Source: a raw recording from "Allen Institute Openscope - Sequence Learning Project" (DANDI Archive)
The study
Head-fixed mice on a running wheel passively watch three 2 s natural movie clips (A, B, C) while two-photon microscopy images visual cortical areas. It asks whether neurons come to predict a learned sequence, and whether this is common to several areas.

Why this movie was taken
One of many recordings made before, during and after A-B-C training; not chosen for its content, so it may be uneventful. Awake female mouse 677038, 116 days old (Cux2-CreERT2;Camk2a-tTA;Ai93), three earlier training sessions on record, 2 min into a random-order session. Anteromedial area (AM), one plane 255 µm deep. GCaMP6f in upper-layer excitatory neurons brightens when a cell fires. Left: fluorescence, fixed contrast. Right: dF/F against each pixel's clip median, 0% black to +49% white, so steady brightness is not shown; speckle is noise. Four raw frames averaged, about 0.42 s per frame, 0-59.25 s; smoothed; 1.16 µm pixels. Onsets (s): B -1.2, B 0.8, C 2.8, grey 4.8, A 6.8, C 8.8, A 10.8, B 12.8, C 14.8, B 16.8, grey 18.8, C 20.8, B 22.8, A 24.8, 26.8, 28.8, grey 30.8, C 32.8, A 34.8, B 36.8, C 38.8, B 40.8, grey 42.8, 44.8, C 46.8, A 48.8, C 50.8, B 52.8, A 54.8, 56.8, C 58.8. Running: 3-4 cm/s at 27-33 s, 2-3 after 51 s, otherwise 0-1.

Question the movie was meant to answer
Which cells, if any, change in fluorescence, when, and is there any relation to the clips, grey screen or running?

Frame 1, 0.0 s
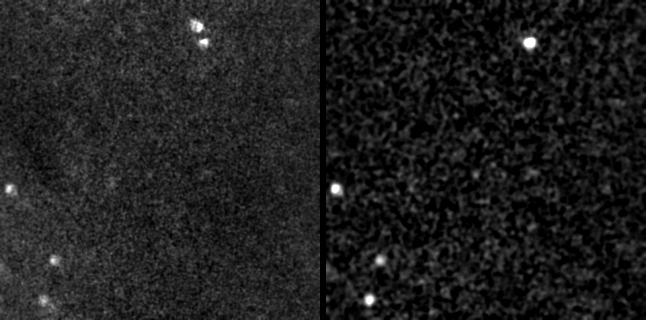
The excitatory neurons here lie in the upper layers of AM, a higher visual area that combines visual input from V1 and other areas with signals related to movement and behavioural state. When one of these neurons spikes, calcium enters through voltage-gated channels and binds GCaMP6f, which brightens within tens to hundreds of milliseconds and fades over roughly a second as calcium is cleared. Each 0.42 s frame therefore reports recent spiking, not single spikes. The experiment asks whether familiar clips, now in random order, drive particular cells, and whether grey screen or running changes their firing.

Clip B has been on for 1.2 s and the mouse is nearly still. Four neurons are well above their own medians: the lower cell of the close pair, one at the field's edge, and two more nearby. The pair's upper cell has bright fluorescence but no dF/F signal, so it is near or below its usual level, perhaps through high resting calcium, strong expression or sustained firing. The rest of the population shows no clear activity, consistent with the sparse firing known in layer 2/3. With no earlier frame, these four cannot yet be tied to B; repeats will test that.

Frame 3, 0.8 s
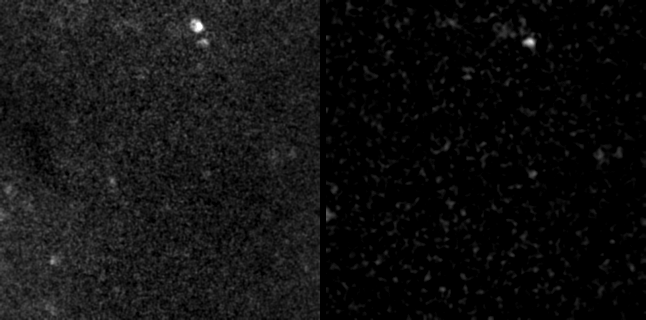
The four neurons active during the first clip B have stopped firing or slowed sharply, and their calcium is being cleared while B is still playing. The edge neuron and the two near it lost most of their signal within about 0.4 s and are close to their medians by 0.8 s. That suits a brief burst followed by pumping and buffering of calcium, at a speed GCaMP6f can follow. The pair's lower cell fades more slowly, to about two fifths of its starting level, probably because it fired more or kept firing longer. At 0.4 s a faint, elongated cell near the opposite margin also appears, late in B, and is gone at 0.8 s.

The whole field also dims after the first frame, but these cells fall relative to the tissue around them, so their decline is real. The dimming is no smaller over the dark blood vessel than over labelled tissue, which favours screen light reaching the detector over a loss of neuropil activity. The pair's upper cell stays bright without dF/F, again pointing to a steady level.

These cells declined before the second B began at 0.8 s, so that onset did not cause it. Its effect cannot be judged yet; a weak signal at the field's edge barely exceeds noise.

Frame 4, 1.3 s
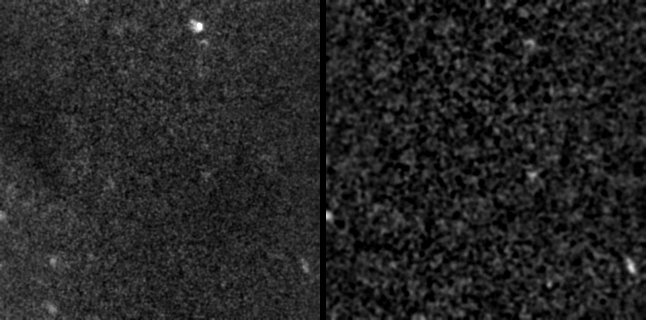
A neuron near the field margin, far from the close pair, fires again early in the second B. Its signal is among the strongest in the field about 0.45 s after B began. That timing allows a visual response, but the same cell was already briefly active at 0.4 s, before this B started, so spontaneous bursts are at least as likely. Its elongated outline may be a soma with part of a dendrite.

A different neuron, cut by the opposite edge, is brightening too. It is not the edge neuron of the first B but lies about 30 µm from it, and it was already slightly raised at 0.8 s, about when this B began, so B need not have started it. The pair's lower cell kept fading despite the new B, so it did not respond clearly. A small central cell is weakly elevated.

The faint rise across the field is as large over the blood vessel as over labelled tissue, so it is more likely screen light than neuronal calcium. The tissue has not visibly moved, so the cells' changes are not explained by a shift.

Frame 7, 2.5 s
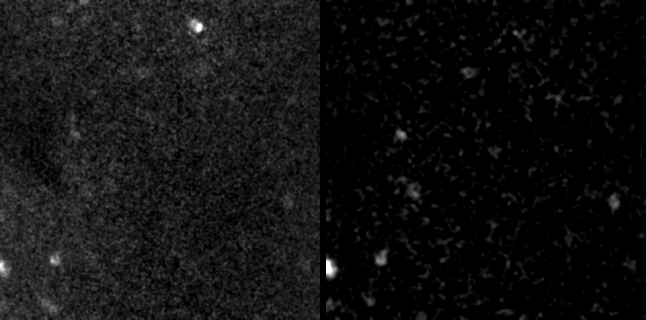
A second group of neurons fires late in the second B. Around 2.1 s, about 1.3 s into the clip, a neuron cut by the field's edge brightens within one frame, as do two neighbours and a more distant cell. The edge neuron is still very bright at 2.5 s and one neighbour stays elevated, but the distant cell is already fading, as after a brief burst. The elongated neuron dims by 1.7 s and is lost by 2.1 s, while the edge neuron active at 1.3 s ends its own burst after 1.7 s.

The two neighbours are the same cells that were active 1.2 s into the first B, so they may respond to a particular moment in the clip; two repeats cannot prove it. The edge neuron is a new one, about 90 µm from the edge neuron of the first B, which stays quiet. So the group is repeated only in part. The pair's lower cell does not fire again.

The background dims by 2.5 s, but these cells brighten against their local surroundings and the tissue's structure is unchanged, so their activity is real. One faint cell on the far side of the field is also rising. C has not begun.

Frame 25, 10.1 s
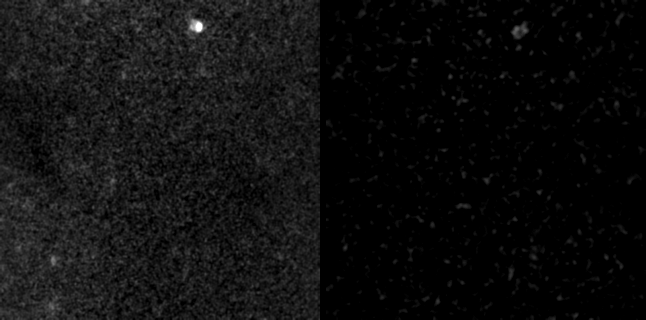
Against otherwise sparse, brief firing, one neuron stayed active for about 6 s across several stimuli. The neighbour of the edge neuron, elevated since late B, grew through C, peaked in grey (about 5.4 s), was still elevated early in A and near its median by 8.8 s. GCaMP6f decay alone would not last that long, so it probably kept firing. Its rise began before C and grey, so neither started it. A weaker cell on the far side of the field also stayed up from late B through most of grey.

Two other neurons fired late in grey, one of them the pair's lower cell. By 7.6 s, 0.8 s into A, the bright neuron at the close pair surged and its branches lit up over tens of micrometres, probably because a strong burst sent backpropagating spikes that opened dendritic calcium channels. It stayed raised for about 2 s. It can clearly still respond, so its usual brightness is not indicator saturation. Several scattered neurons were active with it, perhaps driven by A or by a shared spontaneous event; two of them fired again at 9.2 s, early in C, which weakens an A-specific cause. Running was negligible.

By 10.1 s, in C, only weak activity remains at the pair.

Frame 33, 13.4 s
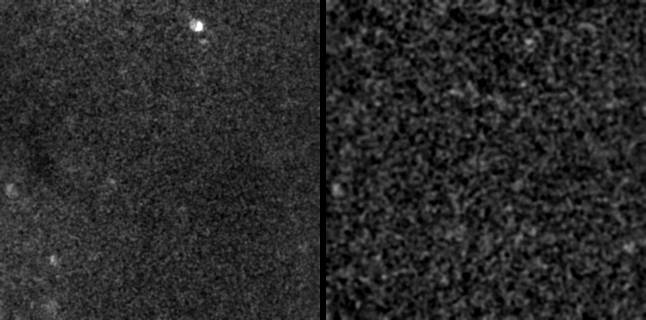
The second A passes with almost no detectable response, and only weak activity appears around the start of B. The bright neuron of the close pair keeps faint activity into early A and is at its median by 11.8 s, about 1 s into the clip; no surge or branch signal returns. So A does not reliably drive it, and its earlier burst was probably spontaneous or dependent on brain state.

The edge neuron of the first B is weakly raised at 13.0 and 13.4 s, at about a quarter of its earlier strength. At 0.2 s into B this could be an early visual response, but with 0.42 s averaging, firing may have begun before onset. The pair's lower cell also shows a weak signal at 13.4 s. It was active in the first B but not the second, so any B drive is unreliable.

The whole field also brightens by several per cent, as it did at a similar delay in the second B. The rise is as large over the blood vessel as over labelled tissue, so screen light explains it better than neuropil calcium. The mouse is nearly still.

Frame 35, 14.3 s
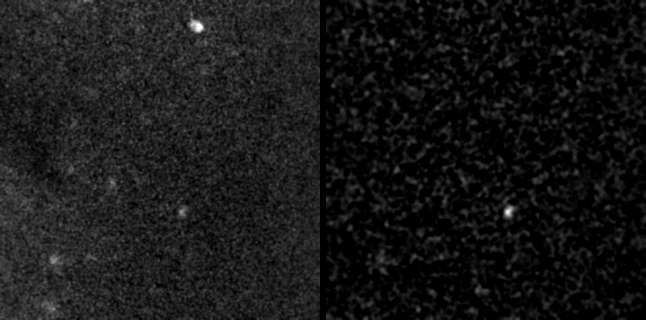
A single neuron near the middle of the field now fires almost alone, late in the third B. Its soma is indistinguishable from noise at 13.4 s, clearly bright at 13.9 s (about 1.1 s into B) and holds that level at 14.3 s. A level that holds for a second frame instead of falling suggests that spiking continued and replaced the calcium being cleared. The cell is bright while the rest of the field dims, and the tissue's structure does not change, so neither a field-wide change nor a focus shift explains it.

The neurons that were weakly active around B onset have already fallen silent: the edge neuron and the pair's lower cell are near their medians by 13.9 s, so their firing was brief.

The two neighbouring cells that fired 1.2-1.3 s into the first two Bs show no comparable response now, nor does either edge neuron, which weakens the idea that they reliably follow that moment of the clip. The central neuron could respond to late B, but spontaneous firing fits equally well; running is negligible.

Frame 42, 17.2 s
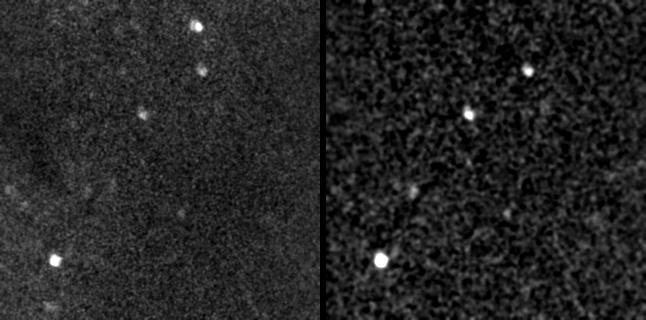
AM neurons take over from one another as clip C gives way to the fourth B, so few are active at any moment. The central neuron that began firing late in the third B peaks around 15.1-15.5 s, then fades over about 1.5 s. It started before C, and its slow course suggests continued spiking rather than calcium clearance alone.

A second neuron, only faintly raised at 14.7 s, becomes strongly active from 15.5 s, within C, and peaks at 16.8 s. Another, near the close pair, is faint from 16.0 s and surges by 16.8 s. Either could follow late C, but only repeats can separate that from spontaneous firing.

The neuron near the field's margin that stayed active from the second B into A fires again: it is rising around B onset and is the strongest by 17.2 s. It was active about 1.3 s into the first two Bs, so this much earlier timing does not support tuning to one moment of B, and the rise at 16.8 s is very early for a visual response.

The diffuse rise also follows C onset. It is no weaker over the blood vessel, so screen light is the likely source. Running is negligible.

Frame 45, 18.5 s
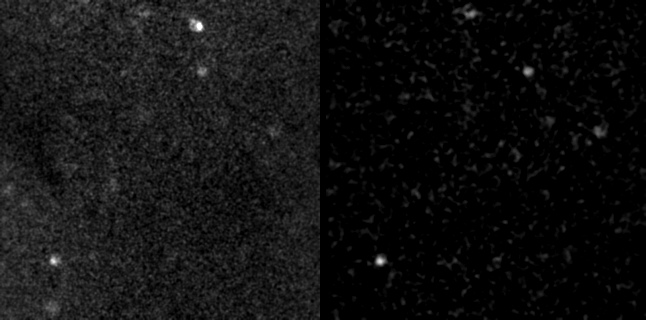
Firing winds down through the fourth B, with no new strong burst. The neuron near the field's margin peaks about 0.4 s into B, then fades steadily but is still bright at 18.5 s, as expected when spiking slows and calcium is cleared. Of the two neurons that became active in C, one falls almost to noise by 17.6 s, so it probably stopped abruptly. The other, nearest the close pair, weakens and then holds a low level, so some spiking probably continues.

Late in B, only weak signals emerge: one cell from 18.1 s and another, at the field's edge near the pair, at 18.5 s. The margin neuron took part in this B as in the first two, but at its start instead of 1.2-1.3 s in. Its usual partner and the strong edge neuron of the second B stay quiet, as does the central neuron of the third, which further weakens late-B tuning.

The field dims sharply by 18.5 s, as it did about 1.5-1.7 s into the earlier Bs. That recurrence, equally strong over the blood vessel, points to screen light. The cells' fading is measured against their surroundings, so it is not produced by this dimming. Running remains negligible.

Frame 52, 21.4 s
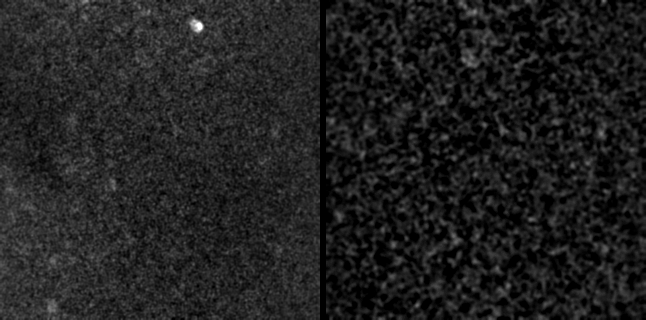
Firing passes to another small set of AM neurons as B gives way to grey. The margin neuron and the cell nearest the close pair drop almost to noise by 18.9 s, while an edge neuron lights up, the same one that was strongly active in the first B. It peaks at 19.3 s and fades over about 1.5 s, as after one strong burst. Its rise, almost at grey onset, is very early for a visual response, so it may belong to late B or be spontaneous.

The neuron that emerged weakly late in B keeps that level to 19.3 s, then doubles to a peak at 20.2 s and stays active to 21.0 s, probably through renewed spiking. An elongated signal nearby brightens with it, perhaps a dendrite or separate cells. Its earlier start argues against grey as the trigger.

By 21.4 s, 0.6 s into C, these cells are near baseline and none fires clearly, while the field again brightens diffusely. During grey the field had stayed nearly level, which fits screen light that varies with the clip. Running is negligible.

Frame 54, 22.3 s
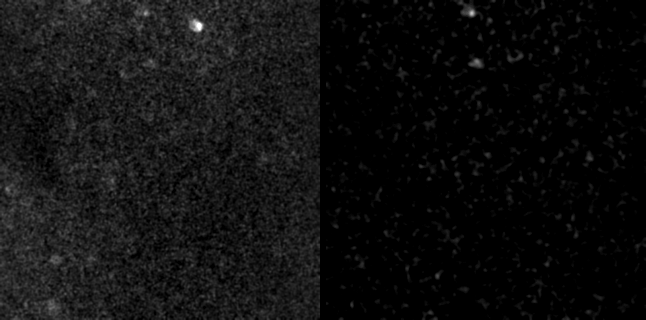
Two neighbouring neurons become active during clip C while the rest of the population stays near baseline. The one close to the field's edge, barely above noise at 21.4 s, is clearly bright by 21.9 s (about 1.1 s into C) and still elevated at 22.3 s. The second, deeper in the field, is faintly elevated at 21.4 s and stands out as a compact soma by 22.3 s. Both stay bright while the field dims, so they are probably spiking, not following the diffuse signal.

Their timing allows a response to the middle or later part of C. But they are not the neurons that fired in the C at 14.8 s, and the edge cell was also active around 18.5-18.9 s, at the end of a B, so spontaneous firing is at least as likely as C tuning. The next B has not begun, and running is negligible. The brightest neuron shows no dF/F change.

The diffuse signal falls about 1.5 s into C, much as it did in the earlier Cs and late in the Bs, which again suggests screen light.

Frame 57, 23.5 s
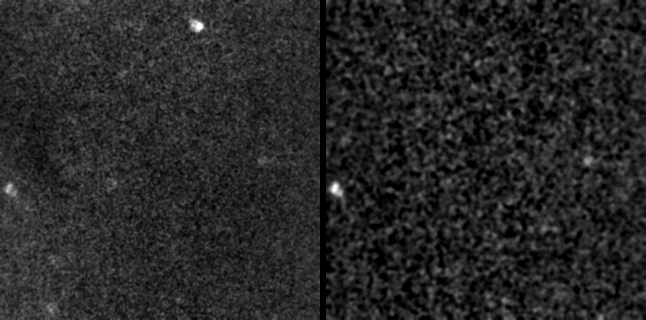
One neuron at the field's edge fires strongly as clip C ends and the fifth B begins. It shows no dF/F at 22.3 s, is clearly bright at 22.7 s, peaks at 23.1 s and has already lost over a third of its signal by 23.5 s. The two-step rise suggests a burst that outpaced calcium clearance, and the prompt fall that spiking slowed soon after the peak. Because it was already brightening around the 22.8 s switch, its firing probably began late in C, though B may have added to it. This is the edge neuron of the first B and of the 18.8 s switch to grey; it also rose weakly near the third B onset. Its bursts therefore tend to fall near changes of stimulus, but not for one particular clip, and spontaneous firing remains possible with the mouse nearly still.

The two neurons active in C fall silent: the one near the edge is lost by 23.1 s and the deeper one by 23.5 s, as expected when brief spiking stops and calcium is cleared. A distant cell is weakly elevated at 23.5 s, barely above noise.

The diffuse rise returns within about 0.7 s of B onset, again pointing to screen light.

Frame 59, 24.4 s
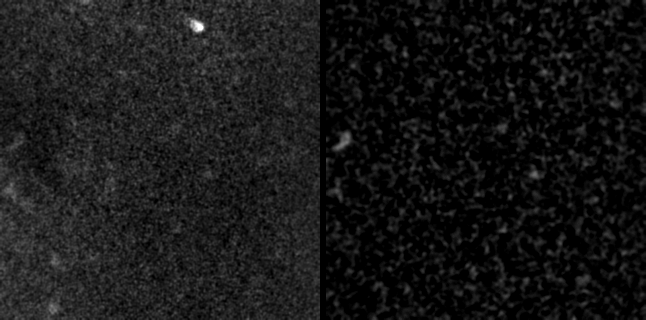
The burst in the edge neuron ends during clip B, and only weak activity follows. Its signal is still strong at 23.5 s but close to noise by 24.0 s, about 1.2 s into B, so spiking probably stopped and calcium was cleared. The drop from the 23.1 s peak takes about 0.9 s, within what GCaMP6f clearance allows, and the tissue's structure does not change, so no focus shift is needed to explain it. Without sustained firing, there is little sign that B kept driving this cell.

The distant cell seen weakly at 23.5 s stays faint at 24.0 s and is lost by 24.4 s. Two other signals emerge late in B: a small one near mid-field, faint at 24.0 s and persisting at 24.4 s, and an elongated one near the edge neuron that becomes clear by 24.4 s, perhaps a dendrite or a partly focused soma. Both hold while the field dims, which favours local calcium, but they are too weak to establish late-B tuning.

That dimming, 1.6 s into B, repeats the earlier pattern. Running is negligible.

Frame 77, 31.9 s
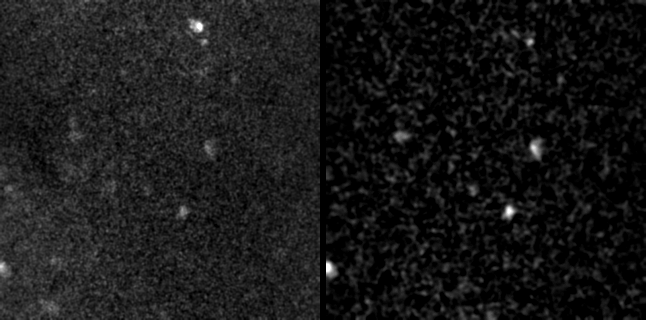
More AM neurons fire, and one stays active far longer than most, as the mouse runs at 3-4 cm/s (27-33 s). The edge neuron bursts once more at 25.2 s, just after the first of three As begins, and a cell at the upper margin fires at 26.1-26.9 s, both before the run. At 27.3 s a neuron near it flares strongly for under 1 s, with a cell cut by the edge. From 27.7 s a neuron below mid-field is bright, and it remains so through the third A into grey at 31.9 s, through continued spiking, since GCaMP6f decay alone is too short. It is the neuron that fired for over 2 s at rest from 13.9 s, so running is not required for its firing.

Others fire in turn: a cell near the lower margin fades between 27.7 and 30.7 s, while the edge neuron bursts again around grey onset (31.1 s), and a central neuron and a second strong edge cell strengthen by 31.9 s.

Earlier single As drove no such lasting activity, so running or arousal is a better candidate than A, though one bout cannot prove it. In other mice, individual AM cells were tuned positively or negatively to running, and the average correlation was often negative during stimuli (PMC8967903). The image structure does not change with running, so a focus shift is unlikely. The field's dimming through each A is clip-specific, as expected for screen light.

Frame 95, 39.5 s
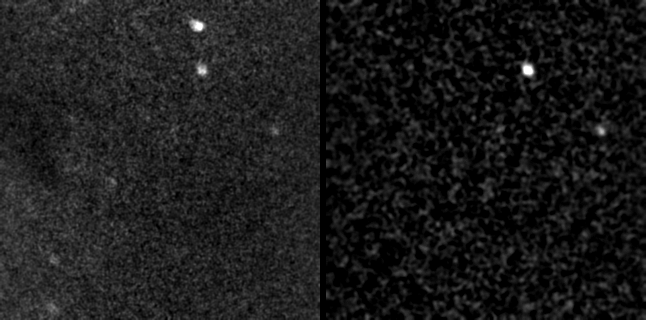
Activity collapses onto one dominant AM neuron in the seconds after running stops. The long-active cell below mid-field is faint by 33.2 s and lost by 34.5 s. The second edge cell peaks at 32.4 s, is still strong at 33.6 s and fades over the next second. The central neuron also fades, along with a few weak signals seen early in C. Their decline near the end of the run (33 s) fits the idea that locomotion or arousal supported this activity, though a single bout leaves chance possible.

A neuron a short distance from the close pair, silent at 31.9 s, is active 0.4 s into C. It is the cell that surged late in the C at 14.8 s. It strengthens to a peak late in A (about 36 s), then weakens from early B but remains bright in the next C at 39.5 s. More than 6 s of elevation requires continued or repeated spiking, probably from recurrent input or a lasting change in excitability. C could have triggered it, but its persistence across three clips argues against simple clip tuning, and the mouse is now nearly still.

A second, weaker neuron emerges within B and persists into C, so C did not start it. The same cell came up late in the fourth B, but not in the other Bs.

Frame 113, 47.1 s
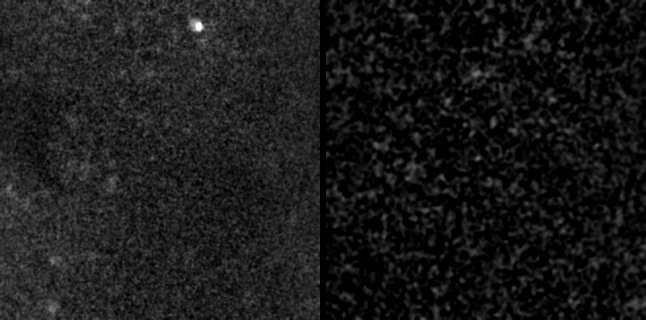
The dominant neuron ends its long active period, and AM returns to sparse, brief firing. Still bright 0.7 s into C at 39.5 s and again at 40.3 s, it is weak by 40.8 s, lingers just above noise to about 42.4 s and is then at its median. Its strong spiking therefore probably stopped near the end of C, with calcium then cleared. The cell stays low after the field's late-C dimming recovers, so the decline is real. The weaker neuron also falls silent by 40.8 s; a barely detectable signal returns at its position in grey, at 44.5 s.

One strong new event follows. The neuron at the field's edge that burst around earlier stimulus changes, silent at 42.0 s, is very bright at 43.3 s, with a weaker distant cell; it falls to a quarter by 43.7 s and both are gone by 44.5 s. The burst began late in B or early in grey. It also fired around the grey onsets at 18.8 and 30.8 s, but not the one at 4.8 s, so grey may recruit it without doing so reliably.

The second grey, which follows grey and so brings no visible change, evokes no clear response, nor do the first 0.3 s of C. Running is negligible.

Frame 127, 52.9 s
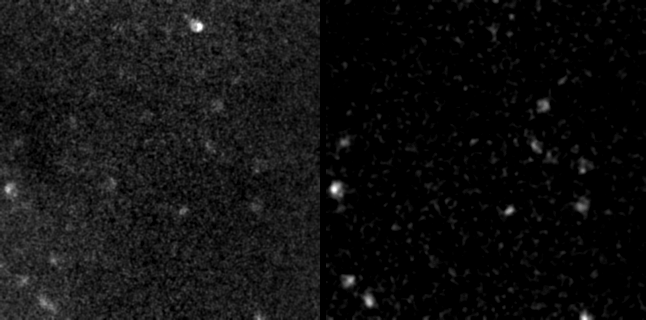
AM moves from sparse, one-at-a-time firing to its most widespread activity so far as the mouse starts running again at 2-3 cm/s. Before that, C evokes only a weak signal in one cell from 47.5 s. The neuron near the close pair then fires a brief burst: it begins weakly at 48.7 s, at the end of C, is strong at 49.2-49.6 s (early A), weak by 50.0 s and gone by 50.4 s.

A neuron near the lower margin is firing by 50.4 s, before the C onset at 50.8 s and around the start of running. Two mid-field neurons join it by 51.3 s and all three strengthen to 52.1 s. Both mid-field cells and the lower-margin cell also fired around the earlier run. By 52.9 s these three remain active, though weaker, and about seven others have appeared, including the edge neuron.

B began only 0.1 s earlier, so it is unlikely to have driven them. Late C could have contributed, but a second rise during running strengthens the case for locomotion or arousal, probably raising excitability through neuromodulators. The cells brighten against a dim field, and the tissue's structure is unchanged, so a focus shift is an unlikely explanation.

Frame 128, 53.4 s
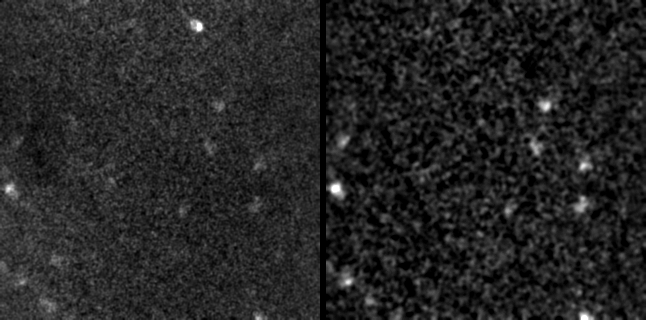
The group of AM neurons recruited around the restart of running mostly holds its activity into clip B, rather than firing one brief burst and going quiet. About eight to ten cells are still elevated 0.6 s into B. The strong edge cell brightens further, and two neurons in the central cluster become brighter and more compact, probably because spiking continued and calcium accumulated. B could have added to this, but all of these cells were already active at or before its onset, so running or arousal remains the better explanation for their recruitment.

The cells do not behave as one unit. A small mid-field neuron and one near the lower margin weaken clearly, consistent with their spiking slowing while calcium is cleared. They fade while the whole field brightens, so the diffuse signal cannot explain their decline, and the gains elsewhere remain after the local background is taken away.

That diffuse rise again follows B onset by about 0.6 s, as in the earlier Bs, and adds equally over vessel and labelled tissue, which points to screen light.

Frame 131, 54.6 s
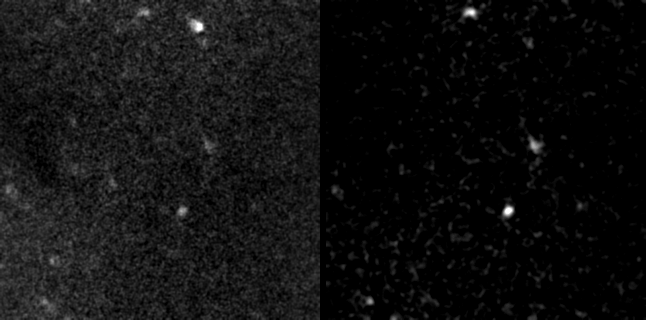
The widespread AM activity breaks up midway through clip B, although the mouse is still running, so locomotion alone does not hold the group active. By 53.8 s the edge cell has halved, and several mid-field neurons and others near the margins fade sharply or vanish, consistent with reduced spiking and calcium clearance. One central neuron disappears at 53.8 s, then returns by 54.2 s and strengthens with a short process by 54.6 s, probably through renewed firing. The tissue's structure stays the same throughout, so focus movement is an unlikely cause of the group drop.

The break-up is not a common silence. The small mid-field neuron that had been weakening resumes, brightening strongly by 53.8 s (about 1 s into B) and staying bright to 54.6 s, while the lower-margin cell recovers slightly and a cell cut by the lower edge flares at 53.8-54.2 s. A neuron at the upper field edge stands out only at 54.6 s. The mid-field and upper-edge cells are bright while the field dims 1.8 s into B, so the diffuse signal does not explain them. Late B could have contributed, but both also fit spontaneous or running-related firing. A's onset at 54.8 s is still to come.

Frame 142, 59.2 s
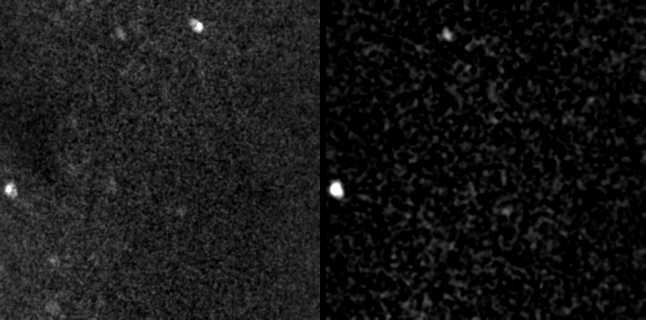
AM activity thins further and passes between a few neurons while the mouse keeps running, so running does not hold any one group active. The upper-edge cell peaks as the first A begins (55.0 s) and fades within it, while the central and small mid-field neurons last to about 56.5 s and are near noise by 57.1 s. A neuron near the upper margin appears in that A, is bright by 56.7-57.1 s, and stays elevated to 59.2 s with ups and downs, probably through repeated spiking.

Another cell, low in the field, is active at 55.5-56.3 s, disappears, then returns at 58.4 s, 1.6 s into the second A. It brightens against its own surroundings with no sign of tissue movement, so the firing is real, but its timing in the two As differs by about a second, which is poor evidence for tuning to A.

The lateral-edge neuron, moderate at 58.4 s, triples by 58.8 s, around C onset, and is still at that level at 59.2 s, the strongest cell in the field. It started before C, which could only have amplified it. This is the neuron that has burst around several stimulus changes. The recording ends without a convincing clip-locked cell; running remains a possible, unproven correlate.

